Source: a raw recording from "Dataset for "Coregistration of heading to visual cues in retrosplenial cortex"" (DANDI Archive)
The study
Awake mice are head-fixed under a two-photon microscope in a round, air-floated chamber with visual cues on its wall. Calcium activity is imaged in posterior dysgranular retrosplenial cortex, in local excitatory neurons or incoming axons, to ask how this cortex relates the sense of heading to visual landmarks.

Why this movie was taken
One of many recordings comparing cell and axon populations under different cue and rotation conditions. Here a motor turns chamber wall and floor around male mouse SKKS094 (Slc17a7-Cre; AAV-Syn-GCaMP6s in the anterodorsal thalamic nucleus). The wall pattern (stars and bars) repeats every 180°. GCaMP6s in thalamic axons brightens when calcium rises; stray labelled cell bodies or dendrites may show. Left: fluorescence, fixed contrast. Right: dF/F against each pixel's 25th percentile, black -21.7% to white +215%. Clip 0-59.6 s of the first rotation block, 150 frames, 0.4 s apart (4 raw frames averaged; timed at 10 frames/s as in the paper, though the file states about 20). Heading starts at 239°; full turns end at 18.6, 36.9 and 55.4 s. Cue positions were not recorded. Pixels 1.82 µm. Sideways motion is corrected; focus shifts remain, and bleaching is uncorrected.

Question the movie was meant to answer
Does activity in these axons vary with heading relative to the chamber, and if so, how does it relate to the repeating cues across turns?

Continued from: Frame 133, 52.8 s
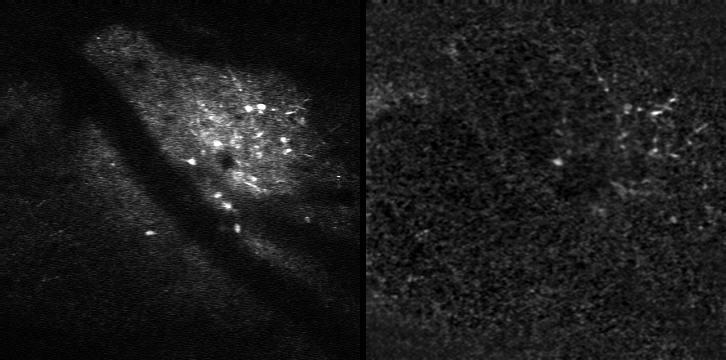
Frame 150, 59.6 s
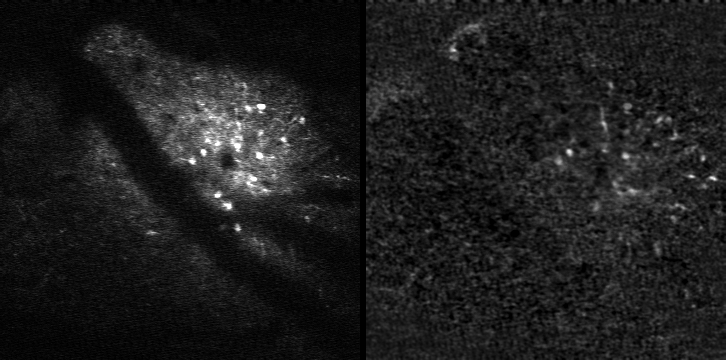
The stray neuron around the bright upper spot probably has a calcium rise as the third turn ends at 55.4 s. Its far-edge fork and the process leaving the wedge are nearly absent at 54.0 s, clear by 55.2 s, strongest at 55.6 to 56.0 s and mostly gone by 58.4 s, largely keeping their outlines, as GCaMP6s decay allows. Lower-border branches become active at 56.4 s, while the upper neuron is still bright, and outlast it. A thin strand above the dark gap and far-edge beads follow at 59.6 s.

The upper outline matches that of 35.6 s, about 400° earlier, so the cell has repeated roughly once per turn but some 40° late; its fork was also visible near 47.6 s, at a very different heading. The lower branches retrace those at 0, 6 and 32 s, whose headings are widely scattered.

The thalamic wedge's diffuse signal rises by about 15% from 58.0 to 59.6 s, but the background texture dips near 59.2 s, so focus may explain it. Axons with different preferred headings would in any case average out, and this clip establishes neither 180° nor 360° tuning.

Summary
Anterodorsal thalamic neurons, many of them head-direction cells in other work, send axons to retrosplenial cortex, where heading can be combined with landmarks. Spikes raise calcium in their boutons, brightening GCaMP6s. Here the chamber turned around a head-fixed mouse, so a heading signal would have depended largely on vision.

Branched processes, probably including dendrites of stray labelled neurons, lit up and faded region by region: lower-border branches at 0, 6, 32, 51 and 57 s, a process near the wedge's tip at 11 and 14 s, a hub beside the dark gap at 16-18 s, an arbor across the unlabelled band at 22-25 and 29-30 s, and an upper-wedge neuron at 35.6 and 56.0 s. Most rose within 0.4 to 0.8 s and faded over 1 to 2 s along preserved outlines while the neuropil's fixed texture stayed steady, so up to 39.2 s calcium explains them better than large focus shifts. At 39.6-40.0 s the tissue shifted in depth and did not fully return, so later changes mix firing with focus. The axon field gave no brief shared volley, but its diffuse signal rose about 29% from 10.0 to 12.0 s and stayed raised until about 19 s.

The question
Not clearly answered, but no structure followed a 180° or 360° cycle reliably. The lower-border branches repeated with the same outline at headings of about 239°, 346°, 151°, 189° and 298°. The arbor repeated after about 150°. The best axonal candidate, a row of beads active from 3.2 to about 11 s, did not return half a turn later or at the matching headings of the second turn in the same plane. Strands just past 180° in each turn (10, 28 and 47 s) had different outlines, and the arbor of 29.5 s was not the process seen at 48.0 s. The nearest to once per turn is the upper neuron, about 40° late. Two turns in one plane are too few to exclude tuning, and a flat field average would not, because axons preferring different headings would cancel. Answering needs single boutons followed over more turns, with focus controlled.

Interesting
1. Branched arbors look too thick and radiating for fine thalamic axons. They may be dendrites of retrosplenial neurons that took up virus through axons reaching the thalamus, since the two regions are densely and reciprocally connected (PMC7488606). I am moderately confident they are dendrites, but their origin is a guess. A depth stack could trace them to cell bodies; histology could check for local labelling.

2. The lower-border branches fired at least three times before the depth shift, at 0, 6 and 32 s, at unrelated headings. Arousal or movement is a likelier driver than heading, but this is a guess. Pupil and running records, with a calcium-insensitive marker in the same cells, would test it.

3. A compact bright spot across the band is steady to 39.6 s, drops within 0.4 s, recovers near 47-52 s and is faint at 59.6 s, with little sideways movement. The tissue has probably shifted in depth, perhaps with posture or blood volume; I am fairly confident of a shift, not its cause. Rapid volumetric imaging alongside vessel diameter and body video could test this.

